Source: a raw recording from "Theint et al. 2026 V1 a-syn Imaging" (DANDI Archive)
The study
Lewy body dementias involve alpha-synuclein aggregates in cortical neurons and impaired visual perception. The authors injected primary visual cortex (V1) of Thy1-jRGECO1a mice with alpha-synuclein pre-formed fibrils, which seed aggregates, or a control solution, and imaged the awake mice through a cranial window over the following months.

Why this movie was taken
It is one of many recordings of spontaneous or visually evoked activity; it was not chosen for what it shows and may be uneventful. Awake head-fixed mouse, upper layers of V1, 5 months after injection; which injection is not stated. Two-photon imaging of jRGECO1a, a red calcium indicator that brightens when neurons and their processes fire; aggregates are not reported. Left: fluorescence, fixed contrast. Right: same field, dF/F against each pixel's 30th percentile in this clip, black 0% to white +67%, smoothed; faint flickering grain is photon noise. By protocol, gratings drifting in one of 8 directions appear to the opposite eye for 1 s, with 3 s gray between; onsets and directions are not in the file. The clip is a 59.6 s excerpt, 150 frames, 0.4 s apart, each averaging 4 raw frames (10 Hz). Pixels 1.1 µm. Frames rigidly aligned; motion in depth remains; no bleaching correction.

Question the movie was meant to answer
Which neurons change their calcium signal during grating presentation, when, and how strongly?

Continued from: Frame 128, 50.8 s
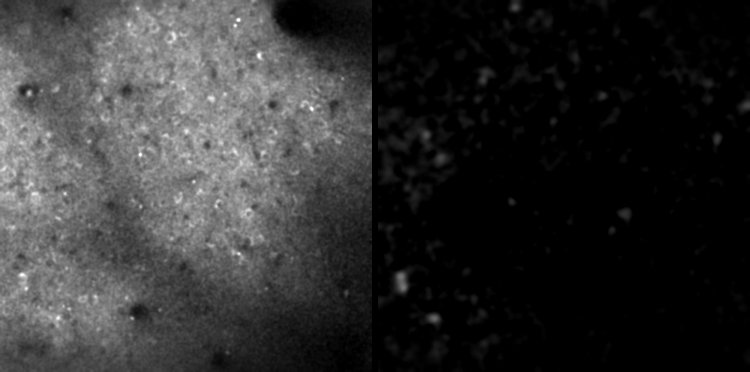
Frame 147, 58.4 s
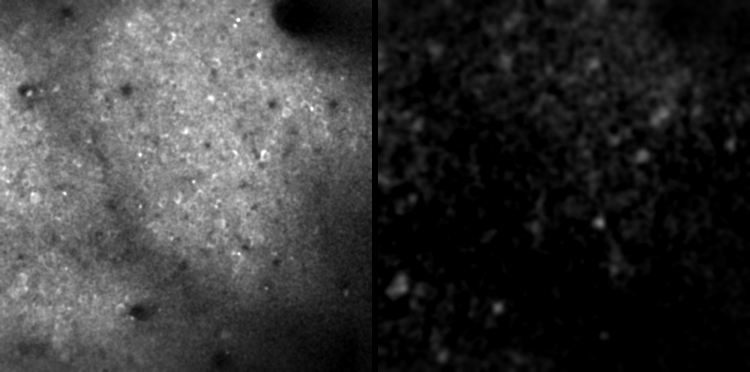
Two neighbouring pyramidal neurons above centre become active twice, 4 s apart, at 52.0 and 56.0 s. The stronger cell is the one that burst at 44.0 s and rose weakly near 48 s, so it is now following the spacing of the gratings and may be driven by them. At 52.0 s a right-side soma and a lower-left group are also strong. Most fade by 53.2 s, and other bursts follow without that rhythm: a soma below and right of centre and one at the lower left at 54.0 s, and a left-side one at 54.8 s.

At 56.0 s the strongest cell is another soma below and right of centre, set in brightened neuropil. It roughly halves by 56.4 s and is near baseline at 56.8 s, so the faint spot at 57.2 s is probably renewed firing. Two touching somata left of it appear only then.

The neuropil dips at 52.8, 55.6 and 56.8 s, then recovers at 57.6 s along the top and left and by 58.4 s mainly at the top and upper right. The area below centre stays low, so input to this patch probably returns region by region.

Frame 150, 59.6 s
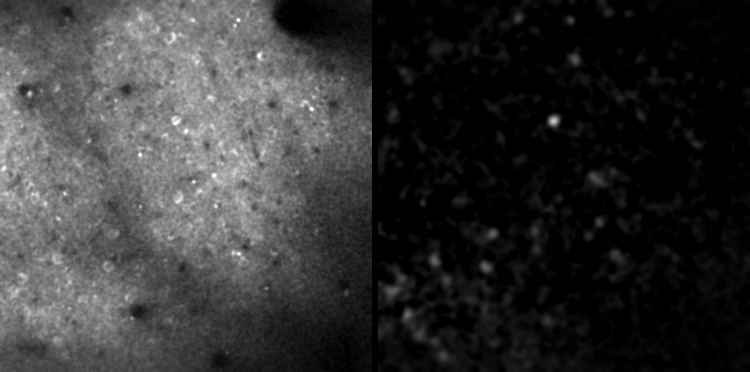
Neuropil activity dips once more, and one pyramidal neuron above centre fires strongly as the field begins to recover. At 58.8 s the soma right of centre and one of two touching upper-right cells strengthen modestly, and several left-side somata appear. By 59.2 s almost all signal, including the neuropil, has dropped below baseline, most below the centre. A brief fall in shared input explains this, as in the earlier lulls.

At 59.6 s the neuron above centre goes from weakly raised to a solid bright spot while its surroundings stay near baseline, so it has almost certainly just spiked. It last burst at 52.0 and 56.0 s, so this third burst, 3.6 s later, keeps it close to the 4 s spacing of the gratings and makes stimulus drive more likely for this cell. Neuropil now recovers mainly at the lower left, whereas at 58.4 s it favoured the top and upper right, so different regions lead different recoveries.

The minute ends with credible individual bursts, a few of them recurring at the grating interval, but without stimulus times their assignment stays provisional.

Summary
In upper-layer V1, pyramidal neurons integrate visual, local and arousal-related input. Spikes admit calcium, so jRGECO1a brightens quickly and fades as calcium is cleared; bursts here typically halve in each 0.4 s frame. Over this minute, firing was mostly sparse, with small, changing sets taking turns. On top of this the neuropil rose and fell together across the field, peaking 18% above baseline at 4.8 s and sinking 17% below at 49.2 s, with other rises at 11.2, 15.2, 33.6 and 50.0 s and lulls at 2.4, 10.4, 14.8, 22.4, 39.2 and 43.2 s. More somata were active when it was high. In the lulls the fine bright dots kept about 99% of their contrast while their surroundings lost 10%, so a real drop in shared axonal and dendritic activity fits better than movement in depth. The strongest bursts were a right-side soma at 31.2 s and again at 32.8 s, a right-edge cell at 6.4 s and a left-of-centre cell at 38.0 s. Neither treatment nor aggregate effects can be read.

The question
The movie answers this partly. Onsets and directions are missing, yet a subset of neurons repeats at the 4 s grating interval: about 50 sites do so strongly, against at most two at any neighbouring frequency. One of two other grating recordings, from another mouse, shows the same rhythm; two black-screen recordings of this mouse do not. The clearest cell, at the lower-left edge, peaked in each of the first 12 cycles, from 0.8 to 44.8 s, usually 20-55% above its local background, then stopped. A lower-left neighbour followed most cycles, and a cell above centre joined late (44.0, 52.0, 56.0 and 59.6 s). Of 70 rhythmic sites, 42 peaked within about 0.4 s of multiples of 4 s and 20 some 1.6-2.8 s into the cycle, perhaps onset and later responses. Mean cycle-locked changes were small, 3-15%. Many strong bursts, such as the climb at 24.8-25.6 s, cannot be assigned. Stimulus times are needed to confirm the phase and directions.

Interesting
1. Individual cells kept a 4 s rhythm, but the neuropil did not, although it pulsed every 4 s in another mouse's grating recording. Ongoing fluctuations may mask or replace the shared visual response here. Confidence is moderate for the difference, low for its cause. Aligning many trials to stimulus times while recording running and pupil size would test it.

2. The lower-left edge cell answered successive cycles and then fell silent after 45 s. Responding to every grating suggests weak direction selectivity; stopping could reflect adaptation, a state change or slow drift. Confidence is moderate for the rhythm, low for the cause. Direction labels and a longer recording would help.

3. Neuropil lulls sometimes spread unevenly (48.0-48.8 s), and recoveries favoured different regions at 57.6-58.4 and 59.6 s. Input may reach or leave parts of V1 at different times; in other work V1 neuropil is coherent over at least 200 µm [PMC5519560]. Confidence is moderate for the pattern, low for its cause. Faster wide-field imaging, with a calcium-insensitive marker to exclude residual motion, would test it.

